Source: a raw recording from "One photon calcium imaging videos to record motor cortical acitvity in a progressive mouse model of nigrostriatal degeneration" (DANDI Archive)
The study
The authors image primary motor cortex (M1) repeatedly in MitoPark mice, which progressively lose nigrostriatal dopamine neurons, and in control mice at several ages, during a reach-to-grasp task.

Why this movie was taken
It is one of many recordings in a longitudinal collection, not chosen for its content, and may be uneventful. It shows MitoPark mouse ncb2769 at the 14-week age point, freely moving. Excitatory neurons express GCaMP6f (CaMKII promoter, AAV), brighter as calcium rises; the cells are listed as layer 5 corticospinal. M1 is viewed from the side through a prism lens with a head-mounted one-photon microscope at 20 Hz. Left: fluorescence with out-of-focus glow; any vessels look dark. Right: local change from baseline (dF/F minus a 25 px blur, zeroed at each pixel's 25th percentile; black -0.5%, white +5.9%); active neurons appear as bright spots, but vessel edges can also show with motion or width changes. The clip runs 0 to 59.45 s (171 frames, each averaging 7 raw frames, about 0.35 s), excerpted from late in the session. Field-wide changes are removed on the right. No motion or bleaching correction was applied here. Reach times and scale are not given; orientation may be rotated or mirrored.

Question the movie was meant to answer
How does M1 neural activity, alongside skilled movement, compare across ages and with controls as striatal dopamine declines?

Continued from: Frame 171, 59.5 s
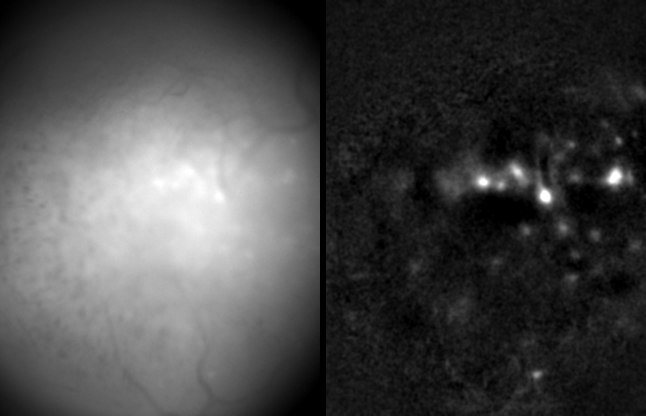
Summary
Layer 5 corticospinal neurons carry motor commands from M1 to the spinal cord, and GCaMP6f reports their recent firing through calcium entry. Throughout the minute only a sparse, changing subset was active. Firing began in the mid-tissue band (0 s), moved to scattered neurons below it by 7.7 s, then spread again near 10 s. Arc neurons stayed bright for seconds, probably through repeated spiking, while close neighbours took over at different times (10 to 24 s). A broad wave re-entered the band at 27.3 to 28.0 s and had largely collapsed by 32.5 s, while earlier leaders in and above the arc fired again. One arc cell led from 33.6 to 38.5 s, and a mid-band cluster peaked near 42 s. A lull followed from about 45 to 50 s. New recruitment at 51 s left the arc silent and narrowed to outer cells by 54.6 s; mid-band recruitment was still growing at 59.5 s. Shared input, perhaps thalamic or cortical, could start the waves, while partly separate drive would explain their divergence.

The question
This movie does not answer the comparison. It covers one MitoPark mouse at one age, without reach times or a measure of dopamine loss, so neither an effect of dopamine nor a link to skill can be judged. It contributes one descriptive sample: at 14 weeks, M1 corticospinal neurons still produce strong, sparse and varied calcium activity. Sustained arc firing (16.4 s), the widest active set (38.5 s), near-quiet tissue (49.7 s) and renewed mid-band recruitment (59.5 s) show that range. Two control clips at the same age show the same sparse turnover and a similar typical active area (about 0.7 to 0.8% of the field). Bright episodes last longer here (median 2.4 s, against 1.6 s in both controls), but another 14-week MitoPark mouse gave 1.5 s, so this does not follow genotype. These are single, separately scaled clips. Removing field-wide changes on the right hides any fully shared signal, including a 5% rise in raw fluorescence near 50 s whose cause is unknown. Uncorrected shifts of about half a pixel affect some frames, notably 18.9, 23.1, 26.9, 31.9 and 50.1 s.

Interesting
1. Neighbouring arc cells changed in opposite directions (11 to 16 s, 19 to 21 s), also in the raw signal, so background subtraction did not create this. They may receive different inputs or inhibit one another through interneurons. I am confident of the divergence, but not of its cause. Motion-corrected traces from many trials, then interneuron silencing, would test this.

2. The same neuron could fire in long and short episodes. The arc's lowest cell stayed bright for about 10 s (11 to 21 s), then for under 3 s near 29 and 35 s, and the outer leader of 10 to 15 s later fired for about 2 s near 31 s. Duration therefore seems to follow changing input rather than fixed sustained and brief cell types; holding a posture might call for the long episodes. The durations are clear; the roles are speculative. Aligning traces with limb tracking and muscle recordings, with electrophysiology to confirm spiking, would test them.

3. Tissue shifts and recruitment were not reliably linked. The 27 s wave and the 51 s wave began near shifts, but active area did not clearly rise after those near 18.9 and 23.1 s, and it was falling during the one near 43 s. Body movement may still shift the tissue without recruiting these cells. Confidence is low, because there are few events and motion can mimic or hide cells. Head accelerometry, motion correction and a calcium-independent reference fluorophore would separate these explanations.

